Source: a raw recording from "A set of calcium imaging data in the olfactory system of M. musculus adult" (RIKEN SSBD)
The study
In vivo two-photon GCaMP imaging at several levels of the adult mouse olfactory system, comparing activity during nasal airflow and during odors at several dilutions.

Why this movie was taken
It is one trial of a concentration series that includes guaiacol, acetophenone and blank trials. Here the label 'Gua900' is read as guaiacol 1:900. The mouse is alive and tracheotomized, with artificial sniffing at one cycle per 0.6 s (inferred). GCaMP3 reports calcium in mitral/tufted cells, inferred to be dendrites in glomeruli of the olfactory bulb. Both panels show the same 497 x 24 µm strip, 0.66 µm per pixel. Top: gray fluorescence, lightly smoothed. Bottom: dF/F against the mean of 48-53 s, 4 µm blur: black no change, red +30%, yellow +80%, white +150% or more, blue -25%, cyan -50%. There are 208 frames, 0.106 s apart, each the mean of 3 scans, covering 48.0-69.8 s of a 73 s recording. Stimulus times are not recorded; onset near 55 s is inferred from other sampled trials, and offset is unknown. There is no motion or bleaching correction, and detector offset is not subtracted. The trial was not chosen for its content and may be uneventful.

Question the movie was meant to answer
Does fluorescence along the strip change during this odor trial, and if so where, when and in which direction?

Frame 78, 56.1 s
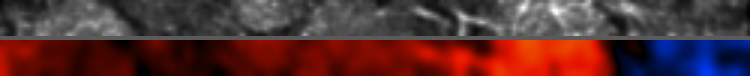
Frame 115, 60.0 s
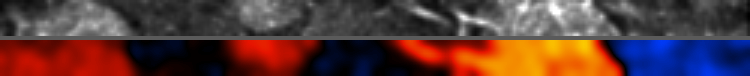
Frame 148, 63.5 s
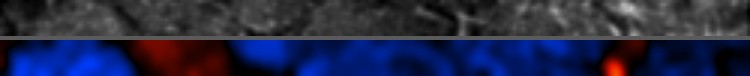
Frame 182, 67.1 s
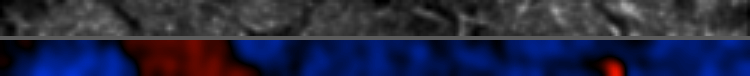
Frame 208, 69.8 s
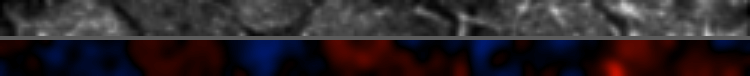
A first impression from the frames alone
A slow focal gain in the gap grows during the odor and outlasts it by about 8 s without following the sniff. Seen: between about 57.9 and 60.4 s the gap-side edge of the excited area moves a few micrometres toward the suppressed side. When the tuft collapses at 62.3 s, a compact focus of roughly +30% is left at that edge and persists to 69.8 s, only slowly weakening. In the fluorescence view a process in the gap is clearer after the odor than before it. The focus keeps nearly the same strength at different phases of the shared swing, unlike the tufts. Inference: GCaMP3 clears too fast to hold such a signal unless calcium stays high. Established elsewhere: odor-excited glomeruli recruit local blood flow over seconds. If the dark gap is a vessel, an activity-evoked diameter change could push the process into the plane, making this a neurovascular readout. Lasting calcium in a single process, or in a labelled non-tuft cell, is the rival explanation.

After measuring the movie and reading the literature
One fine nerve process glows after odor ends
In one mouse's smell center, one thin process out of 75 bright structures in view gained and held brightness after the odor-driven cluster beside it went dark, in three of four odor trials and not in the one blank; lasting calcium is the likelier cause, but a tiny movement is not ruled out.

First, what cannot be settled here: no calcium-insensitive label, vessel dye, depth series or cell body is in view, so the cause is untested. There is one mouse, one strip, one trial per condition.

What is seen is firm. During guaiacol 1:900 a glomerulus lights up within about a second and falls back when the odor ends. One fine process at its rim starts to rise about two seconds later, climbs through the odor, peaks just after it, and stays well above its starting level at 69.8 s. Of 75 bright structures in the strip it alone gained more than 30% after the odor.

The same place brightens for acetophenone at both doses, but only from near odor end, fading over several seconds. Weak guaiacol gives a brief gain. So the sustained signal occurs in 3 of 4 odor trials and not in the single blank. Against 223 other positions it ranks first in all four odor trials and 60th in the blank.

The reader suggested a vessel pushing the process into view. Against that, there is no matching loss of light, the strip hardly moves, and in 2 of 2 acetophenone trials nothing happens until odor end although neighbouring glomeruli were active for six seconds. The blank also shows short bumps with the same outline. In favour of some movement, the added light is wider than the resting process, lies about 1.3 um toward the gap, and the gap floor brightens. A small axial shift, or a second process beside the visible one, is therefore not excluded.

I favour lasting calcium in one labelled process (about 70%), perhaps a mitral-type dendrite (inference). It is not wholly independent of its glomerulus: at rest the two drift together in the blank and in weak guaiacol. The lack of a sniff rhythm is clean only in guaiacol 1:900.

A second thin line, at x=400, shows a delayed, outlasting contrast for acetophenone, but passes the 30% mark at only one dose. It hints that such processes are not unique and does not prove it.

The nearest paper opened, PMC4219419, reports mitral cells with slow rise, slow decay and occasional off-responses in long odors. What is left as new is narrow: one rim process keeping a trace while its own glomerulus is at or below baseline. The source paper could not be found. Averaging and blur could change the measured width but would not create a focal gain tied to odor trials. Tracing the process to its soma beside a structural label would decide.

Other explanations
1. Vessel diameter change or another small, mainly axial displacement bringing a process into focus (reader's reading), ~17%. For: gapward offset, wider profile and brighter gap floor; hyperemia is slow (established). Against: no lateral gain-loss pair, far gap edge moves only 1.1 px, acetophenone shows nothing until odor end, and ~1-s bumps occur without odor. Whether the gap is a vessel is unknown.
2. Glia or another cell with stray indicator, ~10%. For: slow and post-odor; bulb astrocytes answer 10-s odors (Petzold 2008 as described in PMC3578271). Against: labelling inferred to be mitral/tufted; ~1-s bumps suit a neuron better.
3. Whole-field drift, display or baseline artefact, <3%. Against: 1 of 75 structures in Gua900, plain in the gray panel, absent in blank.
4. Uncovering by the dimming tuft: rejected, absolute brightness more than doubles.

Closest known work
PMC4219419 (opened), nearest: mitral cells and glomerular interneurons under 15-s odors. Same: slow rise and decay, responses that keep increasing, occasional mitral off-responses, none in external tufted cells. Differs: single cells imaged, 15-s odors; I saw no comparison of one rim process with its own glomerulus. That comparison is what is left as new.
PMC3578271 (opened): juxtaglomerular neurons with offset-locked calcium responses. Differs: synthetic dye, 2-s odors, transient.
PMC4294165 (opened): in slices, persistent firing in accessory-bulb mitral cells, hyperpolarizing afterpotentials in main-bulb ones; speaks against assuming intrinsic persistence.
PMC3610170 (opened): offset responses in awake mice can come from sniff bursts; artificial sniffing (inferred) would remove that cause.
PMC5719977 (opened): cites Patterson et al. 2013 on an odor afterimage (PMC3761593, not opened), a lead only.

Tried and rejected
- Lateral gain-loss displacement: no loss partner. Pure in-place brightening: not clean either, gain is wider and 2 px off.
- Strip motion: ~0.1 px.
- Decoupling from the glomerulus at rest: not supported in 2 of 5 movies. Decoupling holds only for the post-odor period.
- Sniff independence: clean only in Gua900. The process's subtracted contrast had no rhythm at rest either, so 'loss of rhythm' is not claimed.
- x=400 as a second case: above +30% in Acp900 (+48%) but not in Acp2700 by the census, though its contrast trace rises in both.
- Data handling: frame averaging (3 scans), light smoothing and excerpting cannot create a focal, odor-linked gain of seconds, but they blur the process's true width and limit the axial test. The excerpt cuts off the decay, and the narrow strip cuts off the process. The panel's 4 um blur and baseline set the dF/F size, not its presence in the gray panel.
- A fifth other movie was not available.

